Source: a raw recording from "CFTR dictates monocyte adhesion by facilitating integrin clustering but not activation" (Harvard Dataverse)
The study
The authors ask how CFTR, the protein mutated in cystic fibrosis, affects monocyte adhesion, and which aspects of integrin behaviour are involved. Flow-chamber recordings were made on three experiment days, with or without the chemokine CCL2 and with 0, 10 or 50 µM CFTR inhibitor.

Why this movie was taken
It is one of several fields of the condition without inhibitor and without CCL2 (the latter inferred from the folder label NA, 'Vehicle' in the sheets). 'Rolling' names the assay, not what each cell does. The cells are monocytes, source not recorded for this assay (human blood monocytes elsewhere in the study). The paper describes a chamber coated with P-selectin and ICAM-1; the run label is '5P10I'. Greyscale is transmitted light with DIC-like relief; nothing is fluorescent, so integrins cannot be seen. Dark bands at top or bottom appear to be channel walls. Single panel, 512 x 512 px, about 0.97 µm per pixel (inferred). 200 frames, 0.3 s apart, 0 to 59.7 s, every third raw frame, fixed contrast, no registration or shading correction. Shear stress and time since perfusion began are unknown; no addition during filming is recorded; flow direction is not recorded independently of the images.

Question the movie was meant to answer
How do untreated monocytes behave on the coated surface under flow: do they move, at what speed, or stay in place?

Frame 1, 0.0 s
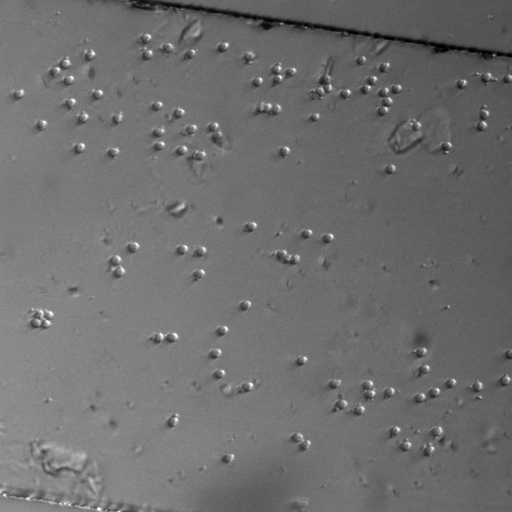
These are monocytes on an artificial vessel wall, which holds just two of the endothelial proteins a monocyte would meet in an inflamed venule. In leukocytes generally, P-selectin binds PSGL-1 on the microvilli, and these bonds form and break fast enough under load to let a cell roll. ICAM-1 is bound by the β2 integrins LFA-1 and Mac-1: bent, low-affinity integrins hold poorly, extended ones can slow rolling, and high-affinity ones arrest the cell. CCL2 normally drives that activation through CCR2. Here neither CCL2 nor CFTR inhibitor is present, so the movie probes the baseline: how far selectin bonds and resting integrins hold the cells against flow.

Roughly ninety monocytes are at the surface, in sharp focus, most of them single and some in pairs or small clusters. Nearly all are compact spheres about 10 µm across, without the flattened lamellipodia of spreading or crawling cells, so they have probably not progressed to firm, spread adhesion. Several carry small attached particles, possibly platelets or debris. The cells are unevenly distributed, with a sparse zone between the upper group and those below, which could reflect uneven coating or delivery. Round shape fits both rolling and early arrest; one frame cannot separate them.

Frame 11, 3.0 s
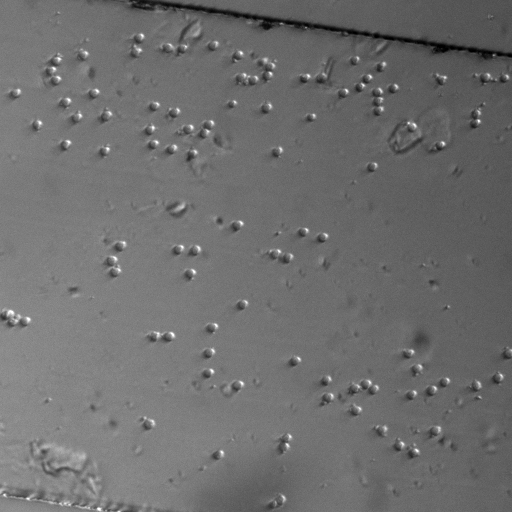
The monocytes are rolling. Nearly all of them shift in the same direction along the channel while debris stuck to the coating stays put, so flow probably runs that way. Most singles cover about 3–13 µm in 3 s, roughly 1–4 µm/s, and a few reach about 6–8 µm/s. Freely carried cells near a wall would usually travel far faster, so bonds are probably holding these cells back: PSGL-1 tethers to P-selectin that break at the rear as new ones form in front. On a lower monocyte an attached particle passes from the trailing to the leading rim while the cell advances about 10 µm (0 to 1.8 s), which supports turning rather than sliding.

Neighbours differ several-fold in speed, so local coating, microvillus contacts or integrin help probably vary; integrin help cannot be separated from selectin bonds here. The compact cluster advances about 25 µm and rearranges into a strung-out chain, probably because it catches more drag. A row of three breaks up: the particle-laden leader slips ahead and is gone by 1.2 s without a clear match, a small middle cell follows at about 10 µm/s, and the rear cell barely moves, so each cell's own tethers decide its fate. A few near-stationary cells may be pausing; 3 s is too short to call arrest.

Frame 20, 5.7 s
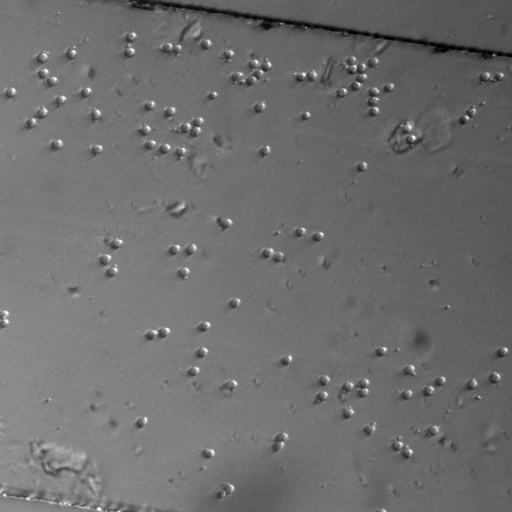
Rolling continues in the same downstream direction, but in some cells it now looks like a series of holds and slips. Most singles still average about 1–4 µm/s. The doublet near the lower wall barely moves at first, is blurred in flight at 3.6 s, and sits about 45–50 µm downstream by 3.9 s, where it almost stops, so its tethers probably failed together and new ones caught it. Near the upper wall, a particle-laden group disappears after 5.1 s as cells appear about 80 µm downstream, against slower monocytes, at 5.4 s. If they are the same cells, flow carried them at no less than about 260 µm/s, which shows how strongly the bonds normally brake a cell; capture of new arrivals is the alternative.

A monocyte beside the surface patch holds until about 4.2 s, then slips some 28 µm and meets the slow cell there, so patch contact or obstruction may be braking both.

A few cells advance less than 2 µm, while neighbours reach them. That could be a transient integrin-supported hold or simply dense selectin bonding; lasting arrest is not shown.

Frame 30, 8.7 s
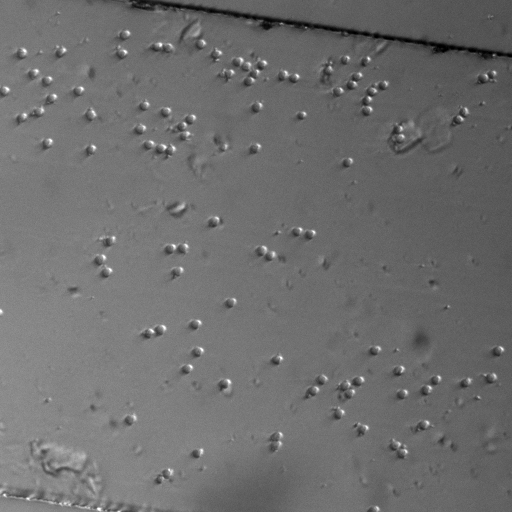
The rolling continues, but this interval adds loss and capture. Most singles still creep downstream at about 1–4 µm/s, yet one near the upper group is gone by 7.2 s with no match downstream. Its last tethers probably broke and flow carried it away. A cell not seen at 7.5 s is in flight against a slow mid-channel roller at 7.8 s and sits beside surface debris about 20 µm further on by 8.1 s, so it was probably caught from the stream, with contact perhaps slowing it first.

The doublet near the lower wall again holds, then slips roughly 55 µm between about 6.9 and 7.5 s, blurred in mid-flight at 7.2 s, and stops, supporting abrupt tether failure and recapture.

A mid-channel monocyte rolls straight over a dark speck fixed to the coating, covering about 12 µm in 3 s without a visible pause. Small surface debris is therefore not enough to trap a roller here; the bonds around it set the pace.

The cells on the surface patch advance about 8–10 µm, so that hold was not arrest. A few others move under 2 µm while followers close in; whether integrins help there remains unknown.

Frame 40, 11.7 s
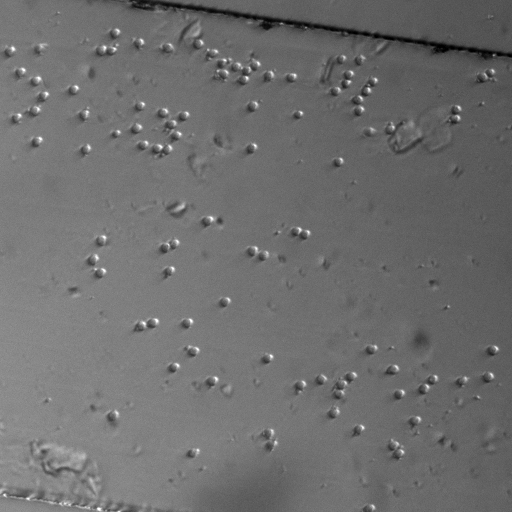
Rolling persists, but this interval shows how easily it fails: individual monocytes hold, slip and re-tether, while others drop off. The cell beside the mid-upper debris, probably the one caught near 8.1 s, is gone from there by 9.6 s. A matching cell sits about 55 µm downstream, among slow rollers. It advances unevenly past them over the next 2 s, so its new bonds brake it quickly without arresting it.

The doublet near the lower wall holds until 9.6 s and is gone by 10.2 s with no match downstream; this time recapture apparently failed. Of the two cells on the surface patch, one slips about 30 µm late in the interval and the other about 8 µm, confirming a temporary hold.

Most singles still average 1–5 µm/s. In one close pair, a cell moves under 1 µm while its partner rolls about 13 µm away. Such local differences suggest uneven tethering, perhaps with resting integrins helping briefly, but a 3 s hold cannot separate that from P-selectin bonds alone. The cells remain round, with no visible spreading.

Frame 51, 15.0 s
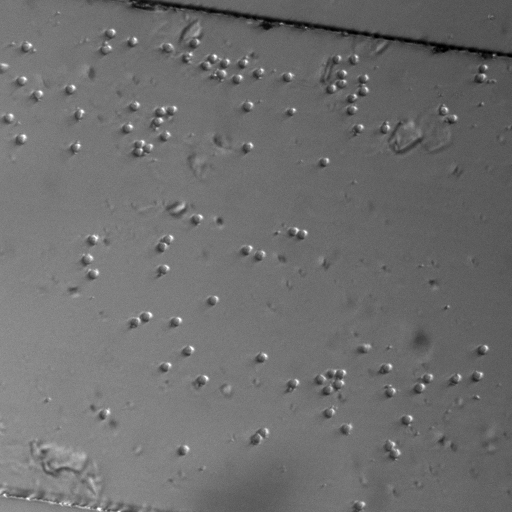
Selectin-type rolling continues, and the interval shows how unevenly bonds in neighbouring cells fail. Most singles still average about 1–5 µm/s. In one trio in the upper group, the leading monocyte advances only about 3 µm in 3.3 s, while its two followers slip 10–13 µm between 13.8 and 14.4 s and pack against it. In the doublet at the lower edge, one cell swings from behind its partner to ahead of it between 13.2 and 13.8 s while the partner barely advances. Its tethers probably failed while the partner's held; cell–cell adhesion may have kept the two together, although rapid recapture would look similar.

Loss continues too: a small monocyte beside the trio is gone by 13.8 s, and one further downstream by 14.4 s, neither with a clear match. A five-cell cluster at lower right has gained a member, probably by capture from the stream. One of its cells moves under 1 µm, the strongest hold here, but resting integrins and dense P-selectin bonding remain equally possible.

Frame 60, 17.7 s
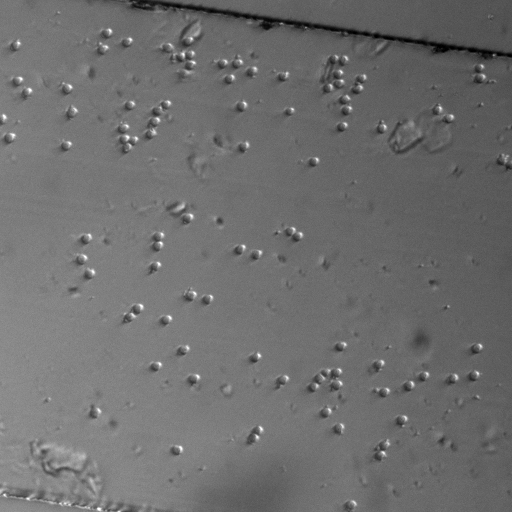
Rolling continues at about 1–5 µm/s for most single monocytes, and this interval shows capture and braking most clearly. By 15.6 s a monocyte appears against a slow mid-channel cell, with no obvious source among nearby adherent cells, so it was probably caught from the stream. It moves ahead at about 15 µm/s until 16.2 s, then slows to roughly 4 µm/s, as expected if more PSGL-1 bonds form; its neighbour may have helped by slowing it through contact.

In the upper group, two cells slip about 15–20 µm by 16.8 s, then slow beside the cells near the debris. A particle-laden companion creeps until 17.4 s, then travels roughly 20 µm in 0.3 s, motion-blurred, so its tethers have probably just failed.

The compact cluster rearranges as it speeds up after 16.8 s. In a lower doublet, one cell pivots past its slower partner, supporting cell–cell adhesion. Lasting arrest and spreading remain absent.

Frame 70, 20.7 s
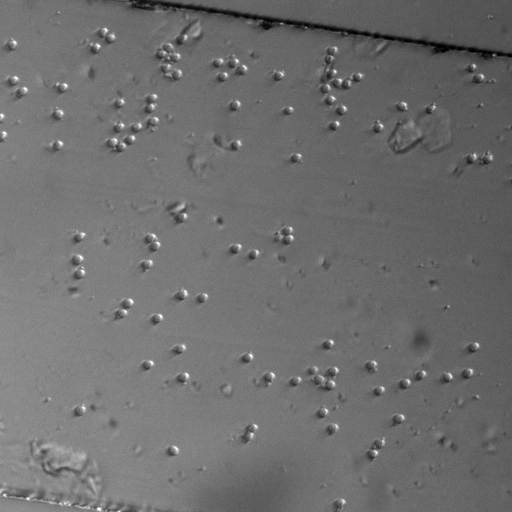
Tether failure is now mostly followed by quick recapture. The particle-laden companion moving freely at 17.7 s is against its upper-group neighbour by 18.3 s and then creeps with it, so either new bonds or contact with that cell stopped it. Near the upstream edge, a leading cell slips about 20 µm between 18.3 and 19.2 s, then slows to 4–5 µm/s. At the surface patch, one of the two cells passes its partner in a jump of roughly 34 µm between 19.2 and 19.8 s, blurred at 19.5 s, and brakes again.

Most singles still average 1–5 µm/s, but a few hold. In a chain of four, the third monocyte advances under 2 µm in 3 s while the first and last cover about 14 µm, and the chain breaks up around it. Near the upper wall, one doublet member stays put while its partner rolls 8 µm ahead. Shear should be similar over such short distances, so tether strength probably differs cell by cell or spot by spot. Resting integrins could contribute, but denser P-selectin bonding fits equally well. I see no spreading.

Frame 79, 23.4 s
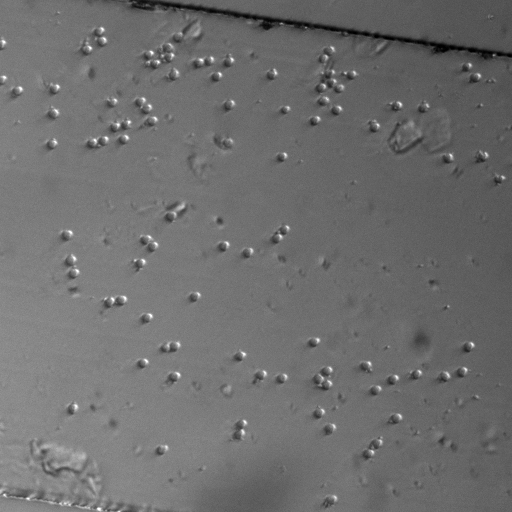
Rolling continues, mostly at 1–5 µm/s, and tethers keep failing locally even within a group. The cluster at lower right loses one monocyte by about 22.5 s, while another member moves under 1 µm. A cell touches a slow roller downstream at 22.5 s, is blurred and moving off at 22.8 s, and by 23.4 s a new one sits against another slow roller about 60 µm further on. This could be one cell released and braked twice, perhaps helped by contact, but separate arrivals are possible.

In an upper four-cell group, the rear monocyte slips about 14 µm between 22.2 and 22.5 s, settles among the others, then moves ahead with the leader by 23.4 s. The other two barely advance, so bond strength probably differs between cells or patches of coating. In a pair within the upper-left group, one cell swings about 20 µm past its partner between 21.6 and 22.2 s while the partner moves only 2–3 µm and the two stay together, as expected if cell–cell adhesion holds them. One mid-channel cell disappears by 22.2 s without a clear match, probably detached. The short holds still do not demonstrate integrin arrest.

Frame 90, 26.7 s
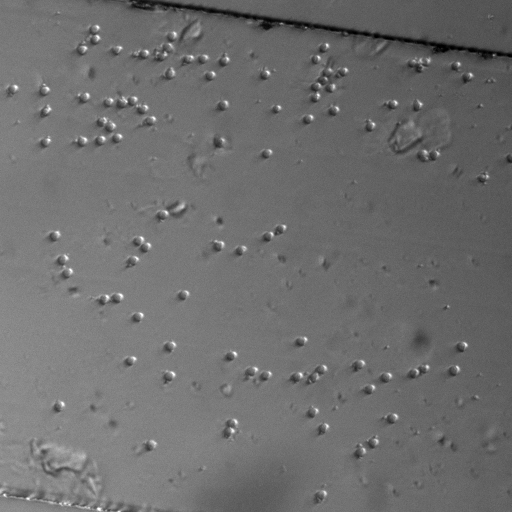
Rolling continues at roughly 1–4 µm/s for most single monocytes, and losses and arrivals at the surface now roughly offset each other. In the mid-lower doublet, one cell lets go: at 24.0 s it is motion-blurred just downstream, and it is gone by 24.6 s while its partner keeps rolling, so only its own tethers failed. A particle-laden monocyte upstream of the surface patch likewise breaks free around 24.6 s.

The upper-left group gains two cells, by 24.6 and 25.2 s, the second beside slow rollers. That one might be the patch escapee, but capture of unrelated cells from the stream is equally possible. Between 26.1 and 26.7 s a cluster of at least three appears near the upper wall, probably delivered as an aggregate; its hold is still untested.

Downstream of the lower-right cluster's trailing cells, one member pulls ahead. Nearby, a roller gains about 19 µm on a neighbour advancing under 3 µm and meets it. Lasting arrest and spreading remain absent.

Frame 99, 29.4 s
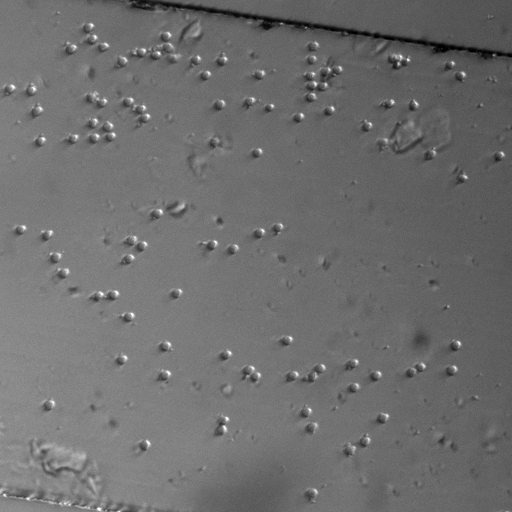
Rolling continues at mostly 1–4 µm/s, with tether failure still usually followed by quick recapture. Near the upper debris, a monocyte travels about 43 µm within 0.3 s after 26.7 s, then advances only 2–3 µm in the next 2 s. New bonds evidently stopped it, whether P-selectin tethers alone or with integrin help.

In the upper-left group, one cell passes its neighbour between 28.2 and 28.8 s, motion-blurred as it moves about 20 µm, and then slows against it. The neighbour barely advances, so only the passing cell's tethers failed; cell–cell adhesion or rapid recapture could have caught it.

Beside the surface patch, the leading cell of a pair slips about 20 µm onto the patch by 27.3 s, blurred at 27.0 s, and creeps across it while its partner stays behind, so the patch slows it without trapping it. A single cell leaves the upper-left group between 27.9 and 28.2 s. New monocytes, probably captured, appear near the downstream edge by 28.8 s and in the upper group by 29.4 s. The aggregate near the upper wall moves about 20 µm, apparently mostly late, yet remains attached: its bonds hold without arresting it.

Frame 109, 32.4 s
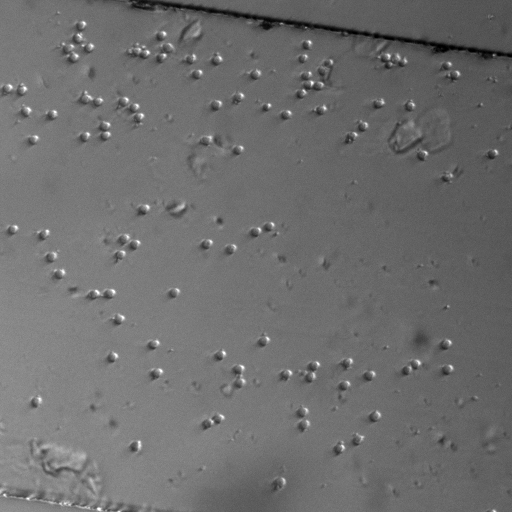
Rolling continues, mostly at 1–5 µm/s, but individual monocytes still lose and regain their hold abruptly. A particle-laden cell near the lower wall slips about 26 µm between 29.4 and 30.0 s, then advances only about 8 µm in the remaining 2.4 s, so new bonds brake it within a fraction of a second. In the upper-left group, two monocytes let go between 30.3 and 30.9 s. One probably re-tethers about 25 µm downstream and keeps slipping; the other has no clear match.

By contrast, the monocyte that crossed the surface patch leaves it without one large jump, covering about 30 µm and overtaking a neighbour that moves about 4 µm. Its tethers are probably few or short-lived.

The aggregate near the upper wall loosens into about four monocytes yet stays bound. A few singles advance only 2–3 µm, which dense selectin bonding or resting integrins could explain. The elongated object that shows again as the upper central group rolls off it is debris fixed to the coating since the start of the movie, not a spreading cell.

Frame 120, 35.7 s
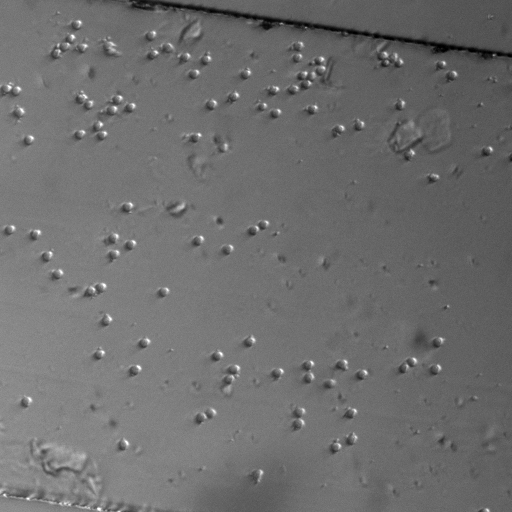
Rolling continues at about 1–5 µm/s for most single monocytes, and failed tethers are often replaced within a fraction of a second. In the left-hand upper group, one cell slips about 20 µm past a neighbour between 33.6 and 34.2 s, then advances only about 3 µm in the next 1.5 s. Its neighbours barely move, so its tethers failed alone; new bonds, perhaps helped by contact with the cells ahead, stopped it. Near the downstream edge, a monocyte slips onto a slower one between 33.0 and 33.6 s; one of the two is soon gone, carried off or out of view.

A lower monocyte slips about 12 µm by 33.0 s, then slows to about 4 µm/s. By contrast, a cell near the upper debris moves under 1 µm in 3.3 s while its neighbours pass 5–10 µm; resting integrins or dense selectin bonds could hold it. The elongated object stays fixed as monocytes roll away from it, supporting lodged debris.

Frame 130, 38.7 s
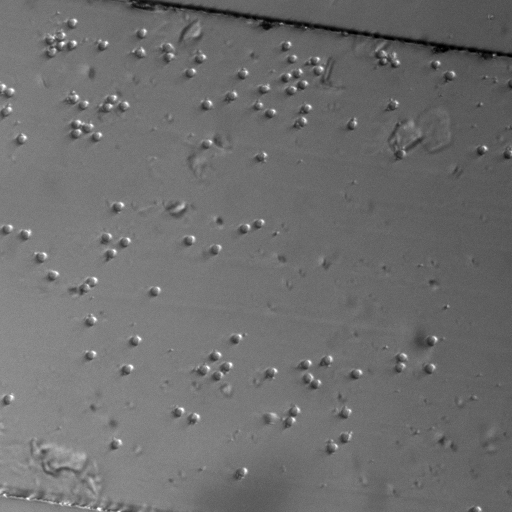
Rolling continues, mostly at 1–5 µm/s, but the longest flights so far show what the bonds are resisting. A monocyte below the surface patch is last seen at 35.7 s, and by 36.0 s a cell appears about 140 µm directly downstream. A particle-laden cell by the mid-upper debris is motion-blurred at 38.1 s and gone by 38.4 s, when a new cell sits against a trio about 100 µm downstream. If each is one cell, flow carried it at roughly 300–460 µm/s, about a hundredfold above rolling speed, until new tethers or contact caught it; the first stopped with no cell near it.

Another monocyte holds until 37.2 s, slips about 30 µm by 37.8 s, and then barely moves. A mid-lower trio gains a member by 36.3 s, probably by capture, while in a nearby pair one cell swings past the other before they separate.

One lower cell moves under 1 µm, as does one in the upper group while neighbours roll up to them; P-selectin bonds alone or integrin help could explain this.

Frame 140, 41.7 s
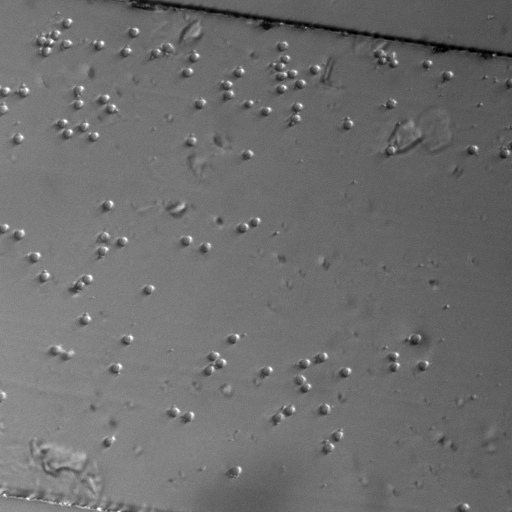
Rolling continues, mostly at 1–5 µm/s, and released monocytes come to rest both beside slower cells and alone. In the upper group, one slips about 30 µm by 39.0 s, then advances only about 5 µm in 2.4 s next to a roller that barely moves. Contact may slow the flying cell long enough for PSGL-1 to engage. A particle-laden cell in the upper-left group, however, slips about 40 µm within 0.3 s by 40.2 s and brakes with no cell touching it, so surface bonds can suffice.

A monocyte in flight at 38.7 s probably supplies the cell ahead of the lower pair by 39.0 s, about 105 µm downstream. New bonds brake it to about 3 µm/s, an ordinary rolling speed, yet it is gone by 41.7 s: recapture is reversible. A four-cell cluster also loses one member after 41.1 s as a cell appears about 135 µm downstream against a single roller at 41.4 s.

The aggregate near the upper wall now moves only 1–2 µm in 3 s, perhaps by sharing load across many bonds; integrin help is possible but unproven.

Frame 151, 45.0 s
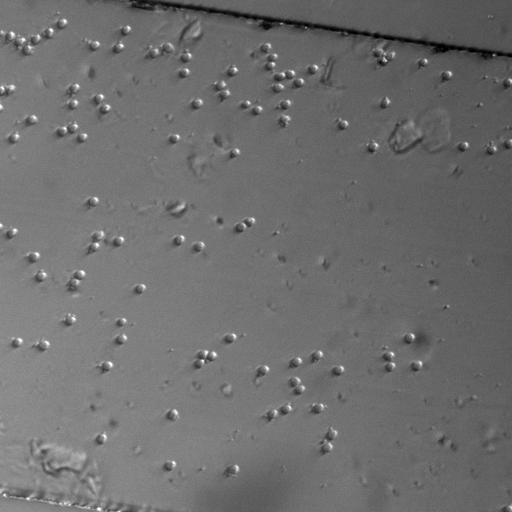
Rolling continues at about 1–5 µm/s for most monocytes, and one arrival shows braking by the surface alone. A cell appears near the lower wall by 42.3 s, possibly the one just lost from the lower edge far upstream. It covers about 20 µm in the next 0.9 s, then drops within 0.3 s to about 2 µm/s with no neighbour touching it, as expected if PSGL-1 tethers accumulate, with or without integrin help. It settles to ordinary rolling, not arrest.

A pair in flight at 41.7 s advances about 22 µm by 42.3 s and brakes; its leader then rolls at about 6 µm/s while its follower makes 1–2 µm/s, so they separate. In the lower pair, the leader is gone by 43.8 s without a match, while its partner keeps rolling.

Another cell touches a slow roller at 44.4 s, and a probable match lies about 100 µm downstream by 44.7 s: contact does not guarantee capture. The upper-left cluster strings out as its members roll unequally. One cell near the upper debris moves under 1 µm, but spreading remains absent.

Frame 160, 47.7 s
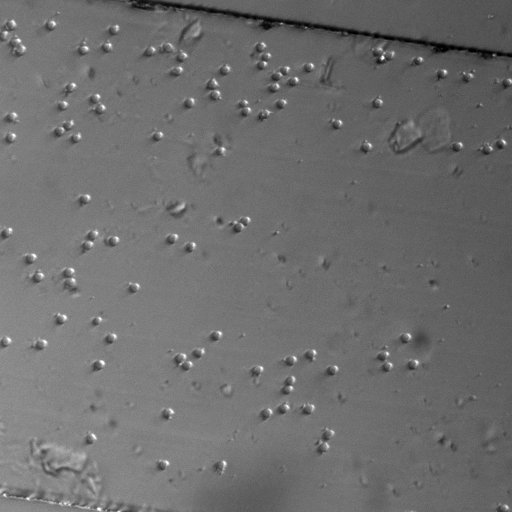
Rolling continues at mostly 1–5 µm/s, and slips still end within a fraction of a second. In the mid-lower trio, all three monocytes move by 45.6 s: one advances about 16 µm and passes in front of a partner that covers only 6 µm. The group then slows to about 2 µm/s. Failure of one cell's tethers probably shifted load onto its neighbours until new PSGL-1 bonds formed. In a nearby doublet, one cell likewise pivots around its slower partner.

A small cell further downstream covers about 24 µm in uneven steps, overtaking a neighbour that makes 10 µm, so its bonds are probably fewer. Near the upper wall, a particle-laden monocyte appears by 45.6 s, moves about 14 µm by 46.5 s and then scarcely advances, probably caught by the surface alone. A faint streak over 100 µm long at 47.4 s is probably something carried freely above the rollers.

The cell near the upper debris still moves under 1 µm and has sat at this spot since the movie began, a hold of about 48 s. That is true arrest-like behaviour, and integrin help is plausible, but it remains round with weaker relief than the rollers, so dense selectin bonding, the debris or a damaged cell could explain it.

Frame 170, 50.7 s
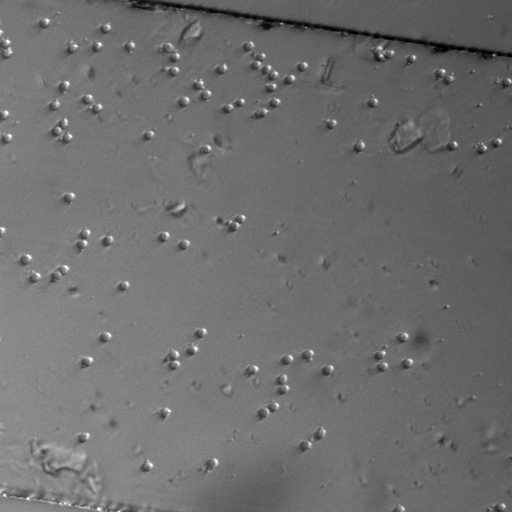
Tether failure outpaces capture here, with at least four monocytes leaving the surface while the rest roll on, mostly at 1–5 µm/s. In the lower trio, one cell is motion-blurred at 48.3 s and gone by 48.6 s, yet its two partners advance only about 3 and 10 µm. Three neighbouring cells near the downstream edge also go: two by 49.2 s, and a small one by 50.1 s after speeding up to roughly 17 µm/s. They lie close to the edge, so recapture out of view is possible. Weak coating or a disturbance in flow could explain the clustering, but chance could too.

In a nearby pair, one cell swings ahead of its partner by 48.3 s and both then slow, so new bonds or mutual adhesion take the load again.

The cell touching the upper debris and the aggregate near the wall still move about 1 µm or less. The first hold now spans the whole 51 s so far, but resting integrins, dense P-selectin bonding and debris contact remain indistinguishable, and no cell spreads.

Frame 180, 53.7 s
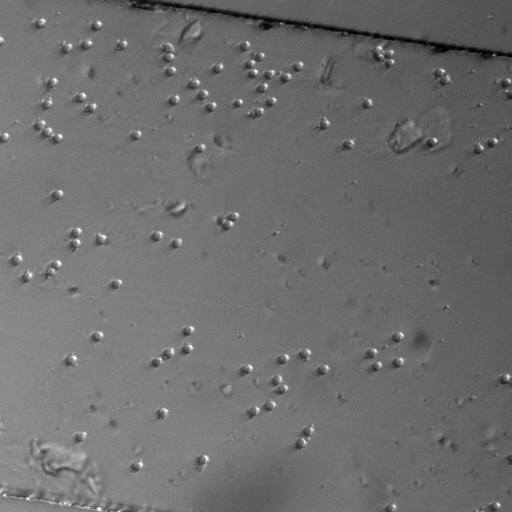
Rolling continues at mostly 1–5 µm/s, but the bonds keep up with failure better than in the last interval: I find no clear loss away from the downstream edge, where several monocytes leave view. Three cells slip between about 51.6 and 52.2 s yet stay at the surface. In the left-hand trio one is motion-blurred as it passes its partners, travels about 17 µm by 52.8 s, then rolls with them at about 3 µm/s. At the surface patch another slips roughly 13 µm and drops back to about 3 µm/s. A third travels about 16 µm and is braked against the nearly stationary aggregate near the wall. PSGL-1 tethers probably re-formed on the patch, while contact probably helped the other two. The shared timing could reflect a brief flow disturbance, but most neighbours barely respond, so chance fits too.

A monocyte enters near the upstream edge, probably by rolling into view. The cell touching the upper debris still moves under 1 µm, as it has since the movie began about 54 s ago, while its neighbour rolls about 6 µm and packs beside it. It stays round, so integrin arrest remains only one explanation.

